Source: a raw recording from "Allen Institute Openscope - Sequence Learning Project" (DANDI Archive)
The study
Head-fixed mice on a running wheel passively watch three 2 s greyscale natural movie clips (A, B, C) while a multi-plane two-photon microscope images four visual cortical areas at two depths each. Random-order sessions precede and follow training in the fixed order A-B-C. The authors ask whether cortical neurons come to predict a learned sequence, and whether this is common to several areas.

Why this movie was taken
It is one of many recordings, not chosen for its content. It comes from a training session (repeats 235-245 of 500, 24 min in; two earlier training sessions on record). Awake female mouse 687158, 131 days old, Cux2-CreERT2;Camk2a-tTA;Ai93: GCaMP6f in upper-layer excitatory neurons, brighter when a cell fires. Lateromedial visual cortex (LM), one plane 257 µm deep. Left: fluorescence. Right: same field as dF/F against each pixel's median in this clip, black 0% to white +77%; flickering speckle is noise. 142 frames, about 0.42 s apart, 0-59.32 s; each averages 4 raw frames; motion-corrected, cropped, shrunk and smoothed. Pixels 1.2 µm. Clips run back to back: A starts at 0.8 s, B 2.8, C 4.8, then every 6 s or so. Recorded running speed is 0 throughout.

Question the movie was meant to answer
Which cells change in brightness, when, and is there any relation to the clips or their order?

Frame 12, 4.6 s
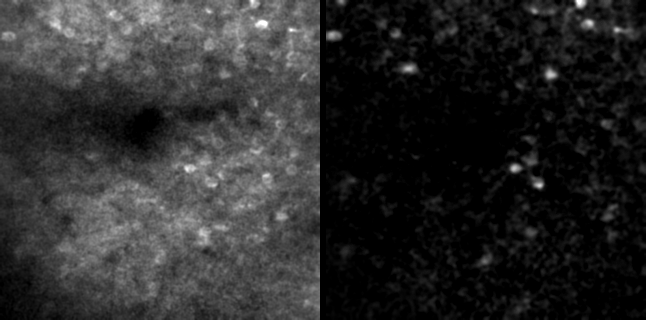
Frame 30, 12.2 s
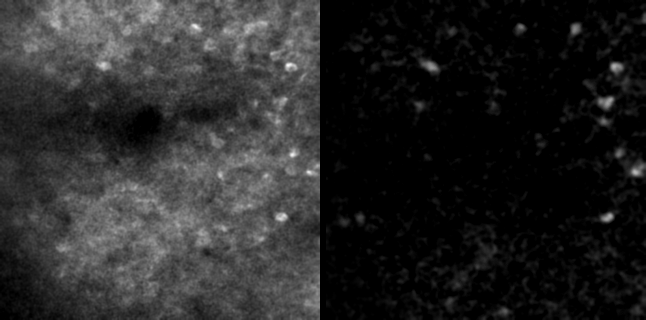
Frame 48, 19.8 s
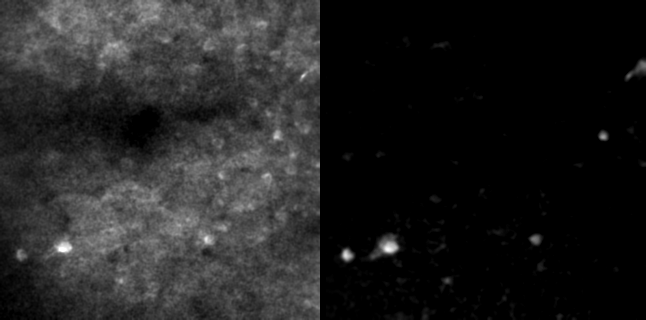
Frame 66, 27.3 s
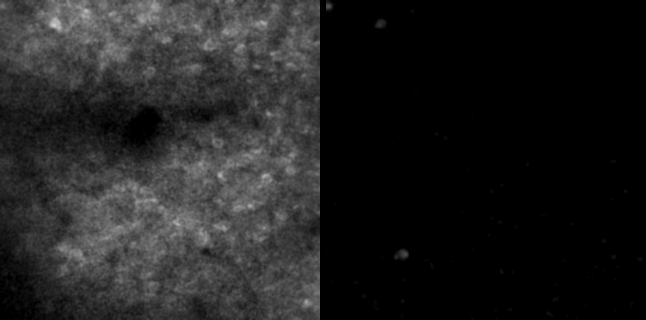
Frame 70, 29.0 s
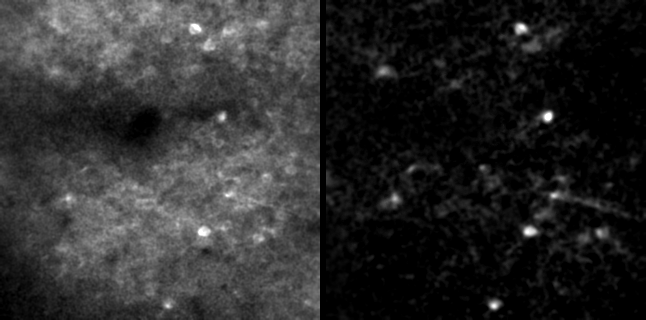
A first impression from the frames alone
One neuron appears to change its preferred moment of the sequence, from C's onset to about 1.2-1.5 s into A. In the frames the same site, matching closely between contact sheets, is active around C's onset in the first three repeats (4.6, 10.9, 16.8 s). It is then silent at that moment. Late in the clip it is intense at 44.2 s (1.4 s into A), faintly raised at 50.1 s (1.2 s into A, not mentioned in the notes) and active at 56.4 s (1.5 s into A). That is three consecutive repeats at nearly one new phase. The close-ups show no obvious A response there at 8.4, 20.2, 32.0 or 38.7 s. Simple loss of focus would make a cell vanish, not change its phase. Inference: a fast change in which part of the sequence drives the cell, or two cells at one lateral position that trade places as the plane drifts. Either matters for claims about sequence learning.

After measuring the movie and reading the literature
One cell swaps its moment in a film
A nerve cell in a mouse's visual cortex fired as clip B gave way to clip C in three repeats, went quiet for about 20 seconds, then fired about 1.4 seconds into clip A in the last three repeats, but chance ordering of an unreliable two-moment cell, or a shift of the imaged plane during the silence, could give the same picture.

First, what is missing. A 500-repeat trace, a z-stack and a pupil record are needed to establish a change of preference; none is available. The test that could be run, shuffling the order of repeats, came out against it: a switch this clean is expected in 10% of shuffles of this cell and 11.5% of searches of the field.

What is seen is one cell. A soma lights up at 4.6, 10.9 and 16.8 s, each time at the hand-over from clip B to clip C: 3 of the first 3 repeats, then 0 of 7. In clip A it answers 0 of the first 6 repeats and then, after a marginal rise at 37.9 s, 3 of the last 3, about 1.4 s after A begins. The 50.1 s event is faint and slightly displaced, so the secure count is three early and two late. The early rises begin before C appears, so late B is as good a trigger as C.

Is it one cell? Early and late strong events share centre, elongation and orientation. A cell directly above or below is not excluded, and the risk is real: structure in silent pixels steps at about 27-30 s, inside the silent gap, probably an axial shift (inference). Yet other cells largely keep their footprints, two keep their phase, and the target had already missed its moment near 23 s.

Is it a switch? Its two phases are far tighter than random timing (P=0.0005). Fifteen of 75 cells have two recurring moments, though about 7 would by chance. Of these 15, two are fully sorted in time, against 1.55 expected. The second, at y 233, x 204, has weak late events and one early-phase event after the step, so it barely supports a shared cause. Thirteen of 15 are not sorted. On the other side, the population pattern drifts through the clip, so repeats are not strictly exchangeable and a slow gaze or arousal change stays possible.

Among 142 cells in three other training movies none shows a full exchange and one shows a weaker form. The nearest paper opened, Xia et al. (PMC8397750), reports several episodes per V1 neuron with largely separate gain changes over weeks. All that is left as new is one LM cell whose exchange looks complete within a minute. The record says nothing on it, and no project paper was found.

Averaging and display did not create the events, but excerpting 10 of 500 repeats could create the apparent order.

Verdict: observation confirmed, cause untested. Two-moment unreliable cell about 60%, exchanged somata 20%, shared gaze or state change 15%, lasting retuning 5%.

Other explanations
1) Axial shift exchanges two overlapping somata, about 20%. For: structure in pixels without active cells steps at about 27-30 s, inside the silent gap, and drifts to about 45 s; early-late structural correlation 0.944 against 0.989-0.991 within blocks. Two of three other training movies show almost none; the third (mouse running) shows a large late change. Against: target centre and shape match; other cells largely keep footprints across the step (median correlation 0.82 against 0.85 within block, centre distance 0.83 against 0.71 px); two recurrent cells keep phase; the B-C boundary near 22.8 s was already missed (dF/F <=0.02), before the step. Deciding test, a z-stack, could not be run.
2) A shared change of gaze or arousal, about 15%. For: a second cell (y 233, x 204) has events at phases 3.8, 4.6, 4.2, then 1.4, 1.15; population similarity is positive among early repeats and slightly negative between early and last ones. Against: that second cell's 4.2 event is at 29.0 s, it also fired at phase 0.3 (31.1 s), its late events are weak; switchers of score >=2 number 4 against 2.2 expected; 13 of 15 two-moment cells are not sorted; same-phase pairs fall only from 36% within to 30% across halves. No pupil record to test it.
3) Lasting retuning or sequence learning, about 5%. Nothing favours it; needs the 500-repeat trace, not available here.
4) Noise, lateral drift (<=0.2 px) or neighbour bleed: rejected for the five strong events, not for the 50.1 s one.

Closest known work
Nearest opened: PMC8397750 (Xia et al. 2021; passages). Same: V1 neurons shown repeated film clips have several brief episodes, each with its own gain changes. Differs: V1, weeks, gain change. Left as new: only one LM cell in which the exchange looks complete within a minute, not shown to exceed chance ordering.
PMC10849505 (Knudstrup et al.; opened, passages): sequence training in V1 layer 2/3; population responses drift slowly within a 30 min session. Differs: population measure, V1.
PMC9481246 (Sadeh & Clopath; opened, passages): much apparent drift in film responses follows behavioural state. Differs: population measure.
PMC10619982 (movie-fields; opened, passages): many fields per visual cell (V1 mean 10.4, AM-PM 6.3, longer film). Differs: no exchange in time.
PMC7318612 (z-motion; abstract only): axial motion artefacts in awake imaging.
Deitch et al. 2021: cited in PMC10849505, not opened.

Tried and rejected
Lateral drift (<=0.2 px). Noise or bleed for the strong events. A field-wide excess of sorted cells: 2 of 15 against 1.55 expected; 4 against 2.2 with the looser score. General phase loss across 28 s (36% within, 30% across, chance 14%). Processing: the dF/F panel uses a whole-clip median, but the same events are in the left fluorescence panel, so it did not make them; 4-frame averaging and smoothing blur onset by about 0.4 s and could hide small footprint differences; display clipping caps the 44.2 s peak; motion correction does not undo axial shift. Excerpting matters most: 10 of 500 repeats can make random order look like a switch. In a check the 20 s and 40 s jumps in two other movies come from template frames; held-out frames are flat. One script failed, rerun corrected.

